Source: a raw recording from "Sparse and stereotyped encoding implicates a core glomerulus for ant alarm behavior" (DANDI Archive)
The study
The authors image odour-evoked calcium responses in the antennal lobe, the brain's first smell centre, of living clonal raider ants (Ooceraea biroi). They ask how alarm pheromones are represented across its glomeruli and how alike this is between individuals.

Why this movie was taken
It is one of many recordings in which ants received an alarm pheromone, a general odorant or paraffin oil (negative control); it was not chosen for what it shows. Here a worker 98-104 days into adulthood received 12% 4-methyl-3-heptanol, an alarm pheromone, from 2.3 to 7.3 s. Olfactory sensory neurons express GCaMP6s (brighter when calcium rises); their axons end in the glomeruli. Right antennal lobe, two-photon; up is lateral, right anterior, though the picture may be rotated or mirrored. Left panel: fluorescence, dim planes brightened. Right panel: largest dF/F among planes against the first two volumes, black 0% or less to white +150%; falls are not shown, and movement or depth drift can cause speckle, patches or bright edges. Maximum projection of 8 of 33 planes, 15 µm apart (35-140 µm deep), so depth is lost; sideways movement corrected per plane, bleaching not corrected. 40 volumes, about 1.2 s apart, 0-47.18 s; 0.385 µm per pixel.

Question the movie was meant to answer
Does fluorescence in the antennal lobe change around the odour, and if so where, when and for how long?

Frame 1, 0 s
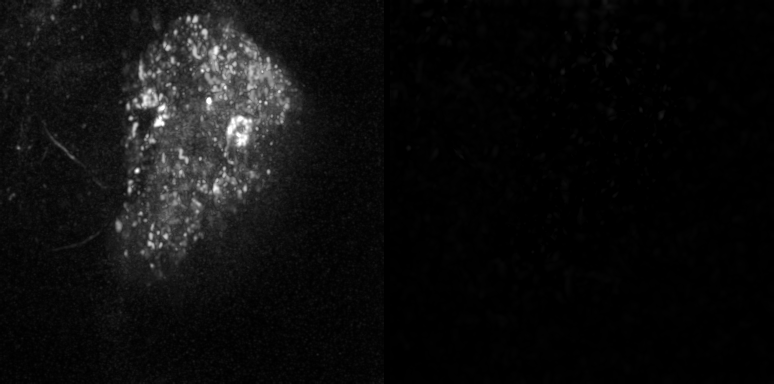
The antennal lobe is at rest, its sensory axon terminals loaded with GCaMP6s and the alarm pheromone still 2.3 s away. Olfactory sensory neurons in the antenna send their axons into this lobe, where they end in glomeruli and pass their signal to projection neurons and local interneurons. In insects generally, neurons sharing an odorant receptor converge on the same glomerulus, and clonal raider ants have roughly 500 of them. When an odorant opens the receptor-Orco channels, the neurons spike and calcium enters their terminals, so a brightening glomerulus would report sensory input, not the output of the lobe. The pulse of 4-methyl-3-heptanol will test whether this alarm signal drives many glomeruli or a select few, and for how long.

Resting fluorescence already outlines the lobe as a densely speckled mass, probably clustered axon terminals and bundles. A brighter ring near the anterior side may be terminals crowding a glomerular rim, but bright resting label could reflect more sensor as easily as more calcium. The dF/F map is almost empty, with only faint scattered flecks and no glomerulus-sized patch. That quiet is partly built in, because this volume belongs to the baseline, so it sets the noise level but cannot rule out steady spontaneous firing.

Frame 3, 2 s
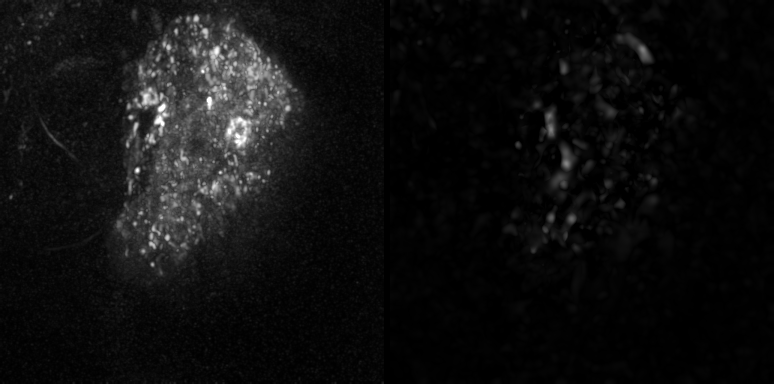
The antennal lobe has just entered the odour pulse, this volume falling at about 2.4 s, but the sensory terminals show no clear odour response yet. The dF/F map now holds a broken chain of moderate, elongated patches through the posterior half of the lobe, plus a crescent on the anterior-lateral rim. That crescent was already faintly present in the volume before the odour, so it cannot report the pheromone.

The tissue probably shifted in depth. Fine fibres outside the lobe changed position and faded, and the posterior margin lost some bright terminals while others came into view, which would produce false rises wherever bright and dark structures lie side by side. Some posterior patches could still be the first calcium entry into responding terminals, since olfactory neurons can fire within tenths of a second of contact. A true glomerular response should hold its place and grow over the next volumes.

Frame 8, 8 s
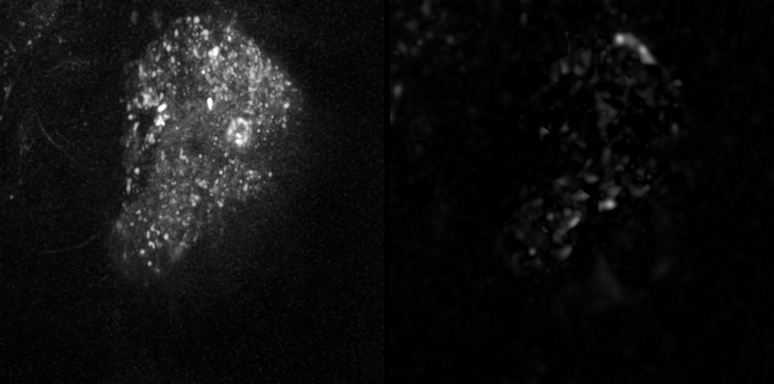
The sensory terminals went through the whole alarm-pheromone pulse without any glomerulus showing a convincing sustained calcium rise. GCaMP6s is slow, so input driven for five seconds should build up and still linger now, about 1 s after the odour ended. Instead, the posterior patches weakened at about 4 s while fainter patches spread over most of the lobe and crowded its medial end, the fullest map of the pulse, but that pattern lasted one volume. The posterior patches returned in nearly the same shapes at about 5 s and almost vanished at 6 s while odour was still on. They have now given way to patches in the medial half, several at sites first seen at 4 s, and both times faint haze rose beyond the anterior-medial border. Patches that switch on and off together, while the resting label keeps its pattern, suggest tissue rocking in depth, so the earlier idea that they mark first calcium entry now looks unlikely.

The anterior-lateral crescent persisted and is brighter now, but it predates the odour and flickered throughout, so it is probably an edge effect. A weak or very sparse response remains possible, hidden by this motion or lying in planes not shown.

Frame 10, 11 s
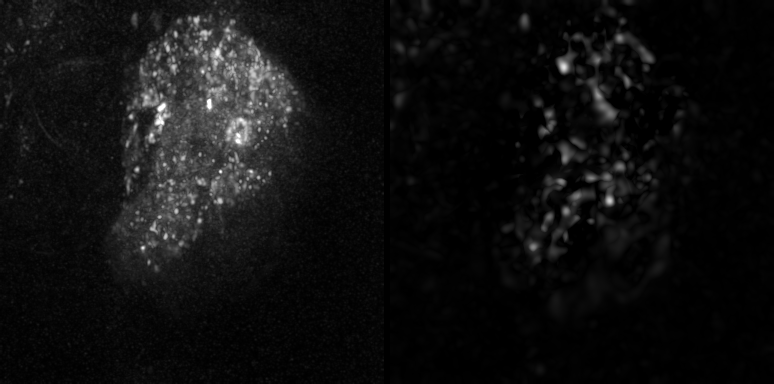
The brain appears to have moved in depth again, about 3.5 s after the odour ended, and most of the new dF/F signal is probably displacement, although one small spot could be a delayed calcium rise. The medial patches of 8 s mostly faded one volume later while a few posterior ones appeared. Now small patches have sprung up across nearly the whole lobe at once, with a faint haze beyond its anterior-medial border. Calcium entry should fill particular glomeruli and then decay, not appear lobe-wide in one volume and spill past the terminals. Fibres outside the lobe also shifted and faded together, as they did around 2 s. Muscle contraction, gut movement or haemolymph pumping could rock the brain this way, but none is visible.

A compact spot just medial to the anterior ring behaves differently: it has risen step by step, from about 15% at 8 s to 20% and now nearly 50%, whichever other patches were on. That suits sensory terminals filling slowly after the odour, but the last step came with the lobe-wide shift. One elongated patch in the lateral half was faint in both earlier volumes and is now stronger. The anterior-lateral crescent has dimmed, yet its pre-odour start still argues against a pheromone response.

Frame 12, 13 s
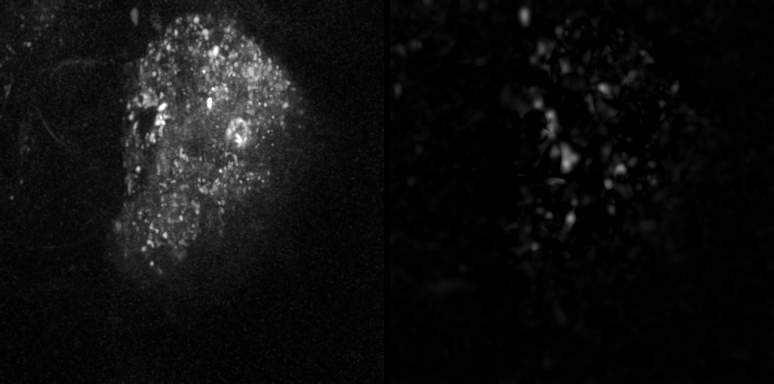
The brain has probably shifted in depth once more, now nearly 6 s after the odour ended, and its return clears away most patches but leaves the compact spot beside the anterior ring. The elongated lateral patch flagged at 11 s held for one more volume, then broke up abruptly along with its lateral neighbours. GCaMP6s signals usually fade over a second or more, so calcium clearance could contribute. However, fibres outside the lobe became clearer again in that same volume and the bright terminals rearranged, so tissue moving through the focal planes explains the loss better. The haze beyond the lobe had already gone by 12 s.

The ring-side spot stayed near 45% through that change, and a second compact spot in the central-lateral lobe also held near 50%. Delayed calcium entry into a few glomeruli could do this; a related study of these ants averages its peak responses over a window reaching past the end of a similar pulse (PMC11265976), so lateness alone does not rule it out. The triangular posterior-central patch also kept its shape after strengthening at 12 s, but it had come and gone at the same place at 2 to 5 s, so displacement remains likelier there.

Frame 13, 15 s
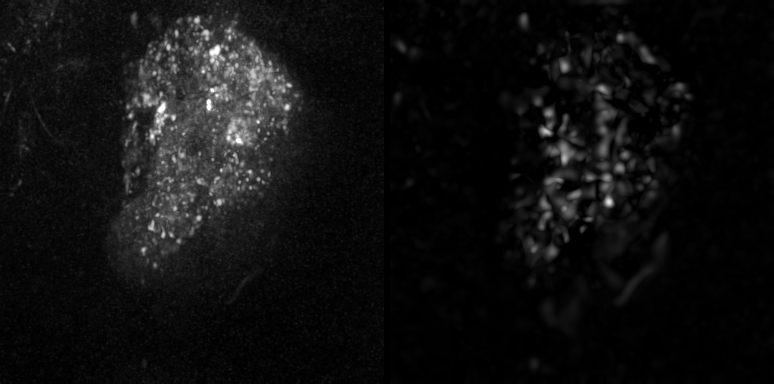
The brain has probably made its largest depth shift so far, about 7 to 8 s after the alarm pheromone ended, and the sensory terminals still give no clear odour response. Patches now crowd the posterior and central lobe, many in narrow shapes interlaced with dark gaps, as expected when displaced terminals no longer match their baseline positions. The anatomy supports this: the rim-like ring near the anterior side has lost its outline, the dark gap at the posterior margin has changed shape, and the medial end looks broader. A curved fibre has also come into view beyond the anterior-medial border, where it produces its own false rise in dF/F.

The triangular posterior-central patch has survived, though narrower and now one among many. Its persistence leaves a late calcium rise in one glomerulus possible, but this shift makes it impossible to separate from moving tissue. Lobe-wide late excitation would not explain the rearranged anatomy.

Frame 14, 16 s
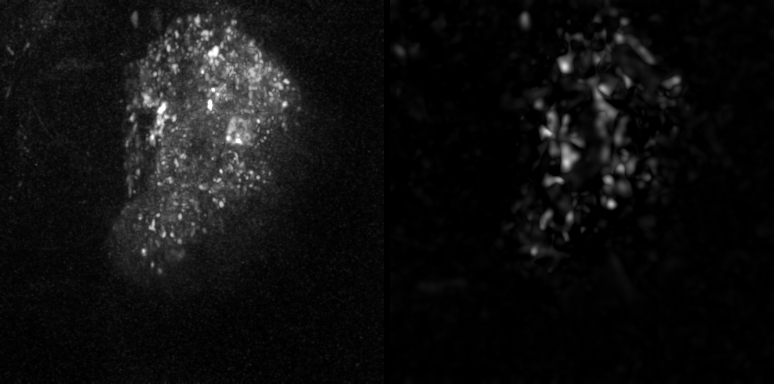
The brain has probably rocked part of the way back in depth, though much of the lobe is still displaced, and the sensory terminals still show no clear alarm-pheromone response more than 8 s after the odour ended. The curved fibre beyond the anterior-medial border has gone along with its false dF/F rise, but the rim-like ring near the anterior side remains blurred. Many medial and posterior-medial patches faded in the same volume as the fibre, which supports displacement as their cause, because calcium clearance would not remove a fibre from view.

The return is selective, however. The triangular posterior-central patch broadened and strengthened, and a pair of elongated central patches persists with sharper edges. Several patches fan out around narrow dark seams beside bright terminals, and the posterior dark gap has changed shape again, so incomplete realignment with the baseline remains the likelier explanation for them. The compact spot medial to the ring and the central-lateral one also remain, near 50 to 65%, but with so much of the map filled, this volume cannot tell slow calcium from displacement there.

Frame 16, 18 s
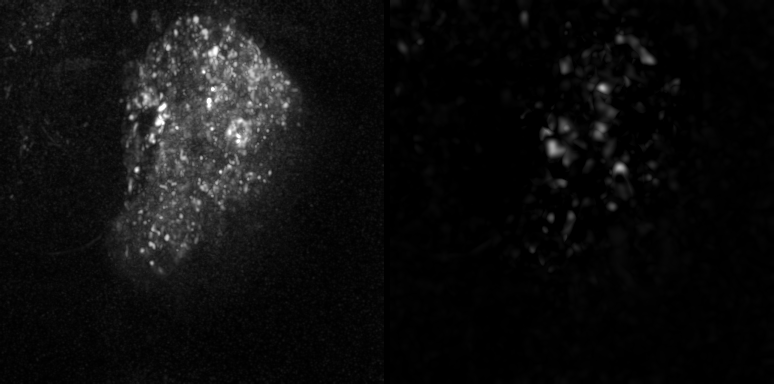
The brain has probably swung back in depth toward its baseline position, and what remains in the sensory terminals, more than 10 s after the odour ended, is a handful of compact spots that may be real calcium. At 17 s the patches filled more of the lobe than at any earlier time, and the central pair partly fused; one volume later most had collapsed. As they did, the anterior ring sharpened, many bright terminals came into view at the medial end, and a thin fibre appeared beyond the posterior-medial border. Calcium clearance can dim terminals but cannot rearrange anatomy this way, so realignment with the baseline explains the loss better.

The triangular posterior-central patch nearly vanished with the rest, which marks it as displacement. Three compact spots did not: the one medial to the ring (nearly 70%), the central-lateral one (about 65%) and one just posterior to the triangle (75%). All three were near baseline when the tissue was about as well aligned at 8 to 10 s, apart from a first small rise beside the ring, and they have climbed steadily since about 11 s. A slow, delayed calcium rise in a few glomeruli now explains them better than misalignment, although a gradual drift of bright terminals into the imaged planes is not excluded.

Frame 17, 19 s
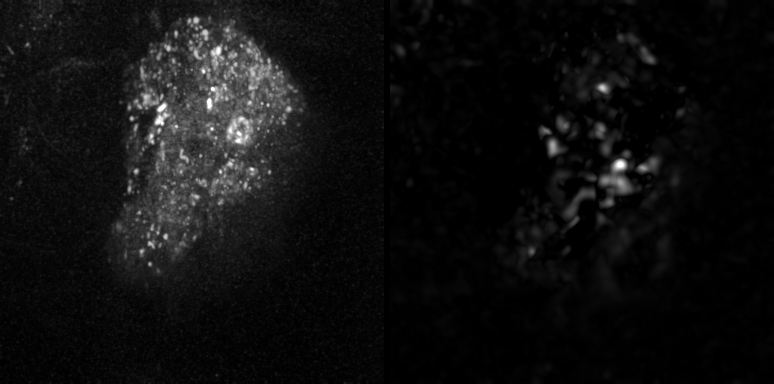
The sensory terminals just medial to the anterior ring have reached their brightest, about 12 s after the alarm pheromone ended, and a delayed calcium rise is the most likely reason, although the brain has shifted again in the same volume. This compact spot has held its place and climbed from about 15% at 8 s to nearly 120% now. The central-lateral and posterior spots stayed high, at 70 to 75%, while the triangular patch and most others remained dark. In another worker given the same odour, a glomerulus in a similar anterior place also began to rise at about 8 s, peaked near 13 s and faded over some 20 s, so a slow response of this kind is plausible.

The last jump needs caution. New patches appeared within one volume in the medial half of the lobe: a cluster medial to the ring and a curved band running toward the medial end. A faint haze spread past the anterior-medial border, where no labelled terminals lie, the thin fibre beyond the posterior-medial border vanished, and several bright terminals at the medial end were lost. Calcium entry would not cause these changes, so displacement probably added to the spot's peak.

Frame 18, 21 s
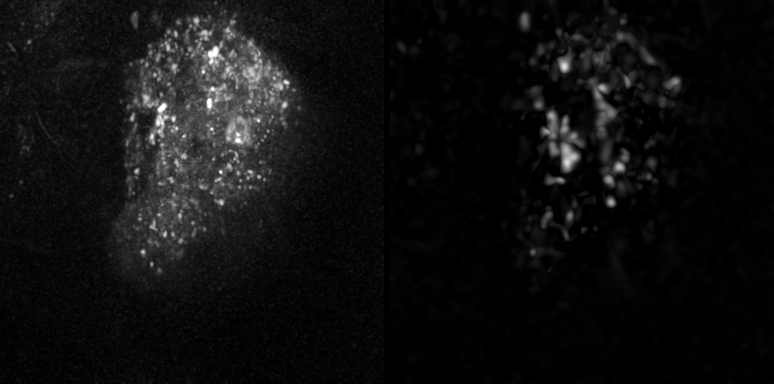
The brain has probably rocked to yet another depth, about 13 s after the alarm pheromone ended, while the sensory terminals at the three compact spots remain bright. A small labelled body has come back into view outside the posterior-lateral border of the lobe after two volumes of fading, and it produces its own false dF/F rise. A curved fibre has come into view beyond the posterior side, and the anterior ring has blurred. Calcium entry would not cause these changes together.

Within the lobe, the curved medial band and the haze past the anterior-medial border have gone. The triangular patch has returned in a posterior-central cluster that fans out around narrow dark seams, with an elongated band in the central lobe, the kind of pattern earlier misalignments produced.

The compact spot medial to the ring is still in place at about 75%, while the broad patch beside it has broken into dots. Its drop from 19 s is probably the loss of the part that displacement added, since it now lies only a little above its 18 s level. Persistence through opposite depth shifts fits lingering calcium there better than a pure edge effect.

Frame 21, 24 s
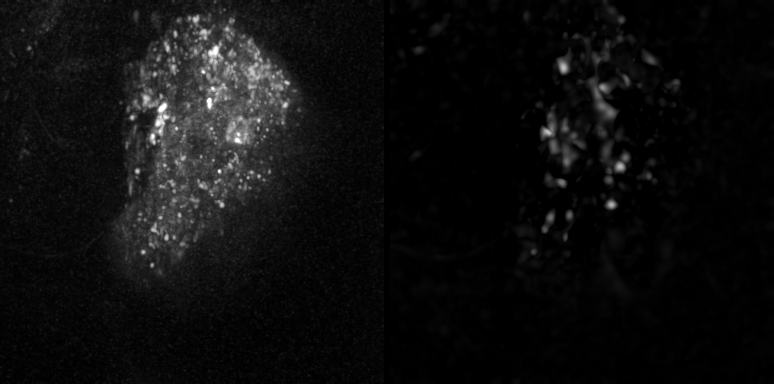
The sensory terminals at the compact spot medial to the ring have kept their raised signal up to about 16 to 17 s after the alarm pheromone ended, while the brain stayed displaced and then moved part of the way back. The spot brightened to about 90% at 22 s and has settled near 70%, and the central-lateral spot eased from 65% to about 55%. GCaMP6s alone would clear faster than this, so calcium would have to be still entering or lingering in those terminals; terminals lying at a constant offset from their baseline planes could also hold a patch in place.

The surrounding pattern behaves like displacement. The elongated central band and the posterior-central cluster kept their places for four volumes around the same dark seams, then the cluster's broad medial wedge narrowed and dimmed at 23 to 24 s. Meanwhile the labelled body outside the posterior-lateral border faded, and a thin fibre came into view beyond the posterior-medial border, so a depth change explains that loss better than calcium clearance. Haze beyond the anterior-medial border also rose and mostly faded. The ring-side spot hardly changed as the wedge lost more than half its signal, which separates the two.

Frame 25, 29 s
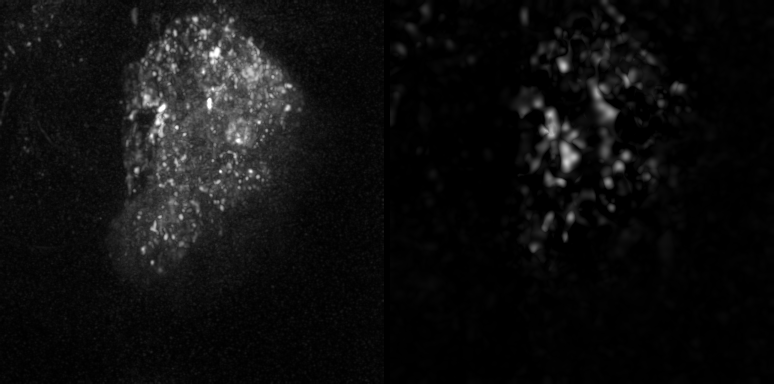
The brain has probably slipped further from its baseline depth, while the sensory terminals just medial to the ring are slowly losing their signal about 22 s after the odour ended. The posterior-central wedge that had dimmed by 24 s recovered over the next volumes and is now broader and brighter. A slow late calcium rise could look like this, but neighbouring patches strengthened around the same dark seams, making a pinwheel that fits a growing mismatch between terminals and their baseline positions better than separate glomeruli firing together.

The surroundings support movement. Haze beyond the anterior-medial border rose at 25 to 27 s and was gone by 28 s, just as dots came into view outside the posterior-lateral border, and a new patch formed at the posterior margin. A compact spot at the anterior-medial edge faded abruptly in that same volume. The spot nearest the ring, by contrast, eased from about 70% to just under 60%, and the central-lateral spot from about 55% to a little under 50%, without following the wedge. A gradual fade at fixed sites suits calcium clearing slowly after a delayed response, though slow tissue drift could mimic it.

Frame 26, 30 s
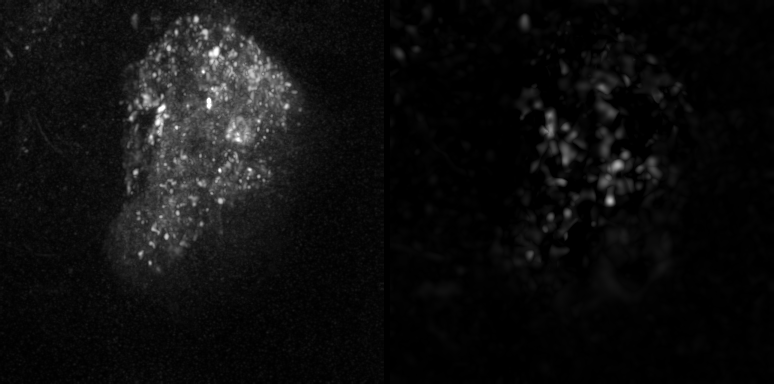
The brain has probably rocked partly back toward its baseline depth, about 23 s after the alarm pheromone ended, without adding a new response in the sensory terminals. The posterior-central pinwheel and the elongated central band dimmed together within one volume, and a compact lateral patch and an anterior-lateral pair nearly vanished. Calcium clearance could dim terminals, but the anterior ring sharpened slightly and a curved fibre came into view beyond the posterior side in the same volume, so realignment explains the loss better. The 29 s idea of a growing offset therefore holds only as a brief excursion.

Medial to the ring, the opposite happened: the ring-side spot rose a little, to nearly 70%, its neighbours spread, and the spot at the lobe's anterior-medial edge came back after fading at 28 s. That edge spot has switched on and off since 4 s, each time with a bright terminal in the resting label and usually with haze beyond the border, as now, so it is a marker of tilting tissue rather than of calcium. The ring-side spot stayed raised through this swing as through the others, which keeps a slowly fading calcium signal likely there, with movement adding small steps.

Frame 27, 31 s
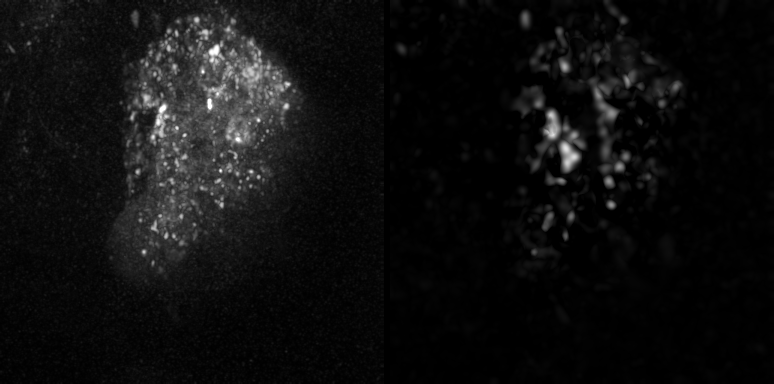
The brain has probably rocked back to the displaced depth it held at 29 s, and the sensory terminals show no new response about 24 s after the alarm pheromone ended. The posterior-central pinwheel recovered its brightness within one volume, in nearly the same shape and around the same dark seam, while the central band strengthened and extended laterally. A second burst of calcium in the same terminals could do this. However, the anterior ring blurred again, the curved fibre beyond the posterior side faded, and the labelled body outside the posterior-lateral border, already in view, became brighter, so recurring misalignment fits better.

The medial cluster went the other way: the spots that gained at 30 s near the ring and at the anterior-medial edge dimmed or shrank, and the haze beyond that border faded. This see-saw supports uneven tilting. It moves the ring-side spot only slightly, from nearly 70% to under 60%, back to its level at 29 s, so its raised signal does not depend on which way the tissue leans.

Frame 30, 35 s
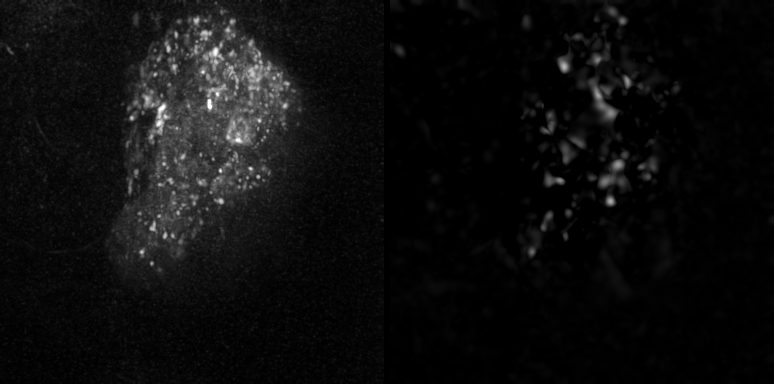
The brain has probably rocked back toward its baseline depth, repeating the swing seen at 30 s, and the sensory terminals show no new response about 28 s after the alarm pheromone ended. The posterior-central pinwheel weakened slightly at 33 s, recovered at 34 s, then lost most of its brightness within one volume. The anterior ring sharpened and a curved fibre appeared outside the posterior-medial lobe in that same volume. The labelled body beyond the posterior-lateral border had already faded at 33 s, while the pinwheel was still strong, so not every landmark moves together. A much brighter body farther out in that direction was visible only at 34 s. Calcium clearance cannot explain these anatomical changes.

The see-saw also recurred: patches medial to the ring strengthened and partly merged as the pinwheel dimmed. The ring-side spot took part, dropping to about 40% at 34 s and regaining 60%, so its level is not free of movement even though its slower course is distinct. The central band lost its medial stretch but kept its lateral wedge. Sustained calcium in that wedge remains possible, though a residual offset is likelier.

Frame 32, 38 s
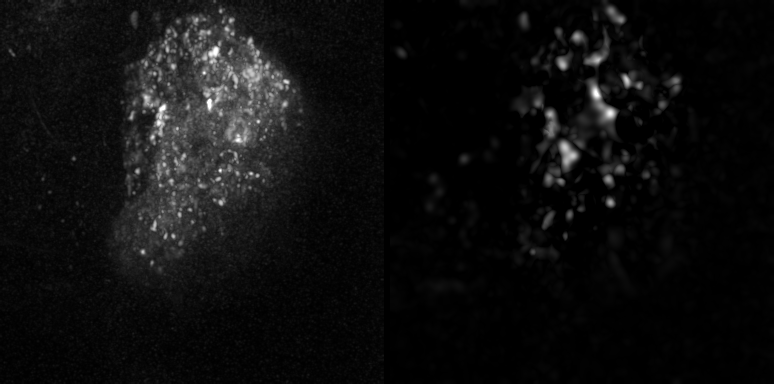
The brain has probably rocked almost back to its baseline depth and out again, while the sensory terminals show no new response about 30 s after the alarm pheromone ended. At 36 s the posterior-central pinwheel nearly vanished and the central band shrank to a dim streak. One volume later both returned in their familiar shapes, with the band and the pinwheel's medial wedge brighter than at 35 s. The labelled body outside the posterior-lateral border disappeared during the collapse and came back on the return, when dots emerged beyond the posterior side; the anterior ring stayed blurred through both. A calcium burst in the terminals could explain the rise, but not the body leaving and re-entering view.

The band's lateral wedge, which I thought might hold sustained calcium at 35 s, collapsed with the rest, so that idea is now weaker. The compact spot medial to the ring survived both swings, at about 55% and then under 40%, while its neighbours shrank on the return. Since 19 s it has fallen by more than half, and the posterior compact spot has dropped below 20%. Such parallel fading suits slow recovery from a delayed calcium rise, although a slow drift in depth remains possible.

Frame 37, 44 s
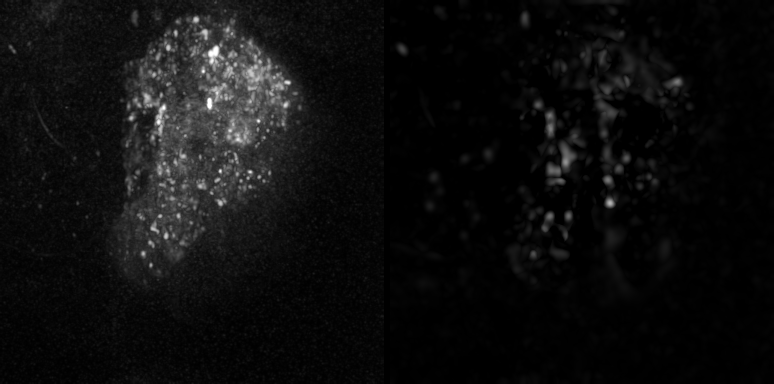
The brain has probably rocked through another full cycle, while the sensory terminals medial to the ring have nearly returned to rest about 36 s after the alarm pheromone ended. The central band and posterior-central pinwheel dimmed abruptly at 39 s, stayed moderate to 41 s, regained nearly the same shapes at 42 s and have now dimmed again. The spot at the anterior-medial edge did the opposite, weakening at 42 s and recovering now, and the haze beyond that border rose and fell with it. This see-saw suits tilting better than independent calcium bursts. The ring-side spot did not join it: it sank steadily from about 50% at 39 s to 25% now, whether the pinwheel was on or off, as expected if calcium is clearing there.

The anatomy no longer pairs neatly with the swings. The ring stayed blurred throughout, the labelled body outside the posterior-lateral border remained in view, and the curved fibre posterior to the lobe was visible even at 42 s. The tissue has probably settled into a new position rather than returned to baseline, so slow drift may also have contributed to the fade.

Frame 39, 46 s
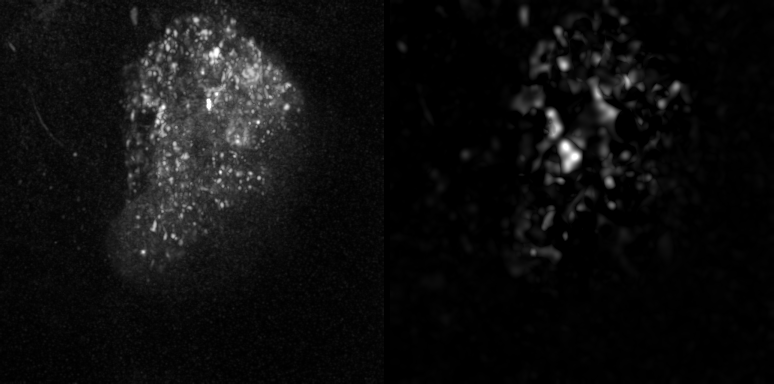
The brain has probably swung out to its displaced depth once more, and the sensory terminals show no new odour response about 39 s after the alarm pheromone ended. The posterior-central pinwheel changed little at 45 s, then its central wedge and the piece lateral to it brightened sharply at 46 s, while the central band extended laterally. The spot at the anterior-medial edge peaked at 45 s and then dimmed, repeating the see-saw. A burst of calcium could brighten the wedge, but in that same volume the posterior dark gap shrank, many bright terminals at the medial end were lost, and a curved fibre seen beyond the anterior-medial border only at 45 s vanished.

The wedge's strongest rises therefore follow recurring tissue movement, not the pulse. The compact spot beside the ring has meanwhile faded to little more than 10%, even as displacement brightens the wedge most, so the two do not share a cause. Weak or sparse input elsewhere could still be hidden by motion, or lie in planes not shown.

